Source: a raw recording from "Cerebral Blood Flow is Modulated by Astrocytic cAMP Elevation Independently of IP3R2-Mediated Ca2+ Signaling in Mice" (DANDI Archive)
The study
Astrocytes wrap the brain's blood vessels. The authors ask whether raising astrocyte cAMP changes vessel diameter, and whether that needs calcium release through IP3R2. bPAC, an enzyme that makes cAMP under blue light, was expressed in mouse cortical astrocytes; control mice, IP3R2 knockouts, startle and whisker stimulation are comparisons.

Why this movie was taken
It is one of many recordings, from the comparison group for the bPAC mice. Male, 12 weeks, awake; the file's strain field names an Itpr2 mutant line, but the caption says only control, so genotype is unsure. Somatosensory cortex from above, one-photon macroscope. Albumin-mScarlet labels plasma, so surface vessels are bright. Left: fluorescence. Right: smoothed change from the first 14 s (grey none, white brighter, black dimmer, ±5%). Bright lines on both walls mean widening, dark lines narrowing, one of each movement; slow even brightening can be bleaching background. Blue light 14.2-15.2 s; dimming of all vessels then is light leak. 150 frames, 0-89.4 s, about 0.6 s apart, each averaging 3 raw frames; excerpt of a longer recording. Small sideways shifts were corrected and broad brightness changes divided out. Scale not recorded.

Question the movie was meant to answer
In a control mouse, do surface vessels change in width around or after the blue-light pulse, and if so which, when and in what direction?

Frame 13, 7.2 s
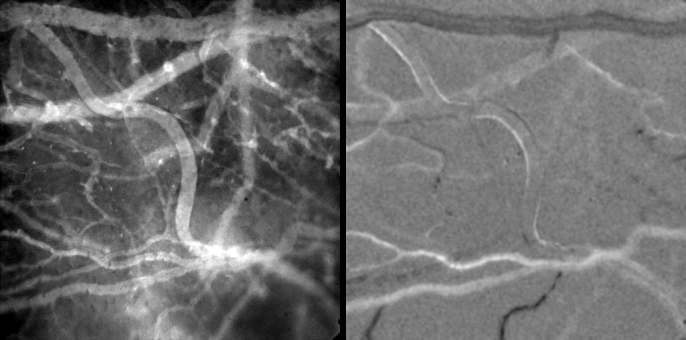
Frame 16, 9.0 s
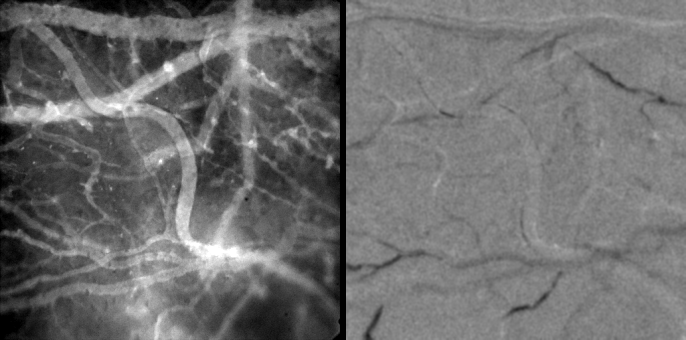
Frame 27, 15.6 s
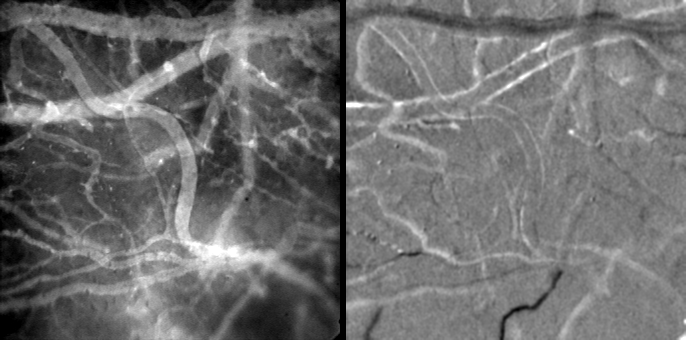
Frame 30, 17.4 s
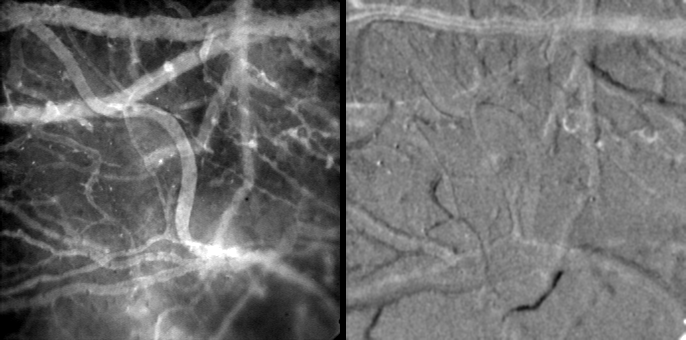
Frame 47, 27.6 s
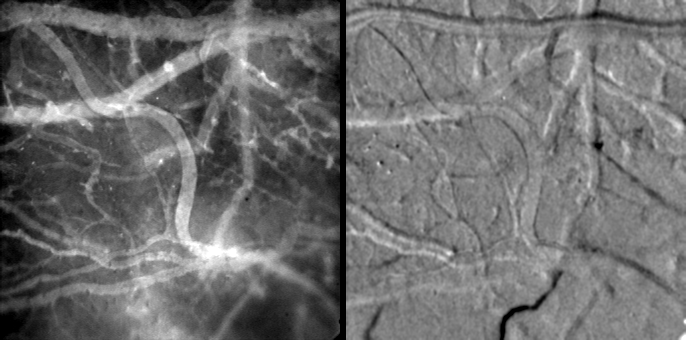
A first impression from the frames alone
A trunk that is otherwise steady widens once, within a second of the light, in a control mouse. Seen: the trunk is at baseline at 14.4 s. It shows paired bright walls at 15.6 s, measured in the notes as about 4-9% wide, and is back by 17.4 s. It never changes as much again and does not follow the winding artery's cycles. Known: blue light alone can dilate cortical vessels, and startle or movement changes arterial tone and pressure. Inference: this may be a bPAC-independent light or startle response. It would add to the early phase of any bPAC result and should be subtracted. A vessel that responds to the event but has little spontaneous vasomotion is also odd, because arteries usually show both.

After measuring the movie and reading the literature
One vessel widened briefly after blue light
In one awake control mouse, one surface vessel widened by about 8% just after a single blue-light flash and recovered within about two seconds; a second control recording shows the same and two others do not, and similar responses to light in control mice are already published, with the cause not tested here.

What was not tested comes first. There is one pulse per movie, no sham or masked light, no movement or pupil record and no vessel label, so the cause of this event is inferred.

What is seen is solid. All four sites measured along the broad trunk are unchanged in frame 25, widen 7-9% in frame 27 and are back by frame 30, apart from a small remainder at the left end; nothing else in 90 s exceeds about 3%. A second wall estimator gives the same result, and the two walls move apart. Edges stay sharp. Processing could not easily produce this. Three-frame averaging blurs timing to 0.6 s and may lower the peak; resizing and shift correction would move both walls together; brightness division acts broadly, while two large mottled vessels do not widen in the same frames. The excerpt covers raw frames 255-704 of 1600, so 'never again' holds only for these 90 s.

The event appears clearly in 2 of 4 control recordings: here and in another subject's, where a branching tree widens 7-19%. It is missing in another recording from this same subject and in a further control, and in neither of 2 bPAC recordings is it clear. It is therefore not a dependable effect of the light in this dataset.

The likeliest reading is arterial dilation through seeing or startle, or by direct light action. Veins staying still argues against a passive pressure pulse. Tissue shift across the pulse is raised in this movie and somewhat in the other responder, but not in the two silent controls, which fits a flinch. It is also raised in a bPAC movie with little widening, which speaks against movement as the sole cause. Chance is not excluded: bPAC movies contain spontaneous widenings that are as widespread.

The first reader's second idea, a responsive vessel with oddly little vasomotion, mostly fails. The trunk is about as variable as the middle winding artery, the upper winding artery widens at the event too, and the responding tree in the second control fluctuates by up to 9%.

The finding is ordinary. PMC10487464, same preparation, reports arterioles of awake control mice dilating to blue LED light and suggests visual sensing and startle. PMC5290324 reports photodilation of arterioles but not veins in naive mice. What remains is a shorter time course in two recordings. The source paper could not be found; its record lists control and startle comparisons.

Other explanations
1. Leak, blur, image shift or processing: about 3%. For: leak dims frames 24-26; tissue shift rises. Against: peak after the pulse, both walls separate, slopes stay sharp, two estimators agree, neighbouring large vessels do not widen. 2. Passive pressure pulse from a flinch: about 10%. For: fast, brief, concurrent tissue shift, trunk type unlabelled. Against: veins measured in both responding movies do not widen; the larger shift at 27-30 s came with about 2% trunk widening; most dural vessels constrict in locomotion (abstract only). 3. Spontaneous dilation coinciding with the light: about 10%. For: one pulse per movie, 2 of 4 controls, and windows with as many or more widening sites occur without light in bPAC movies (25 sites at 43.8 s in 16130356; 24 at 39 s in 16130376). Against: largest event in both responding movies and the same frames in both. 4. Undeclared bPAC expression: about 2%; caption only says control.

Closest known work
PMC10487464 (opened; text only) is nearest: awake control C57BL/6 mice, albumin-mScarlet plasma, thinned skull, macroscope, somatosensory cortex; arteriole diameter rose 17.9 +/- 1.2% (14 arterioles, 5 mice; maximum in 0-10 s) to a 3 s blue LED, attributed to visual sensing and startle, direct light effects not excluded. Same: preparation and dilation without an effector. Differs: 3 s pulse, about 10 s response, 9-cis-retinal given; here 1 s pulse, about 2 s response. PMC5290324 (opened): blue light dilates surface arterioles and not veins in naive mice; fibre light through a chronic window, ketamine-xylazine in the passages read. PMC4181491 (not opened, abstract): most dural vessels constrict in locomotion. PMC4468581 (not opened, abstract): fast flow rise with astrocyte ChR2; uses an effector. Left as new: only a shorter time course in 2 recordings, with no new mechanism.

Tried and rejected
Blur, drift and leak tested by slopes, three levels, a second wall estimator and shifts, and rejected as the cause. Segment obl_C's 42% widening is false: a flashing side branch crosses its half-height line. A check's global-mean z failed (nan) for two movies; replaced by the both-walls-out count, which also finds clear spontaneous events. Width fits of large vessels in 16130385 failed in a check and were repeated successfully for the lower large vessel in a check. The upper-left vessel there is unclear: +2.6 to +2.7% in frame 27, within its noise.

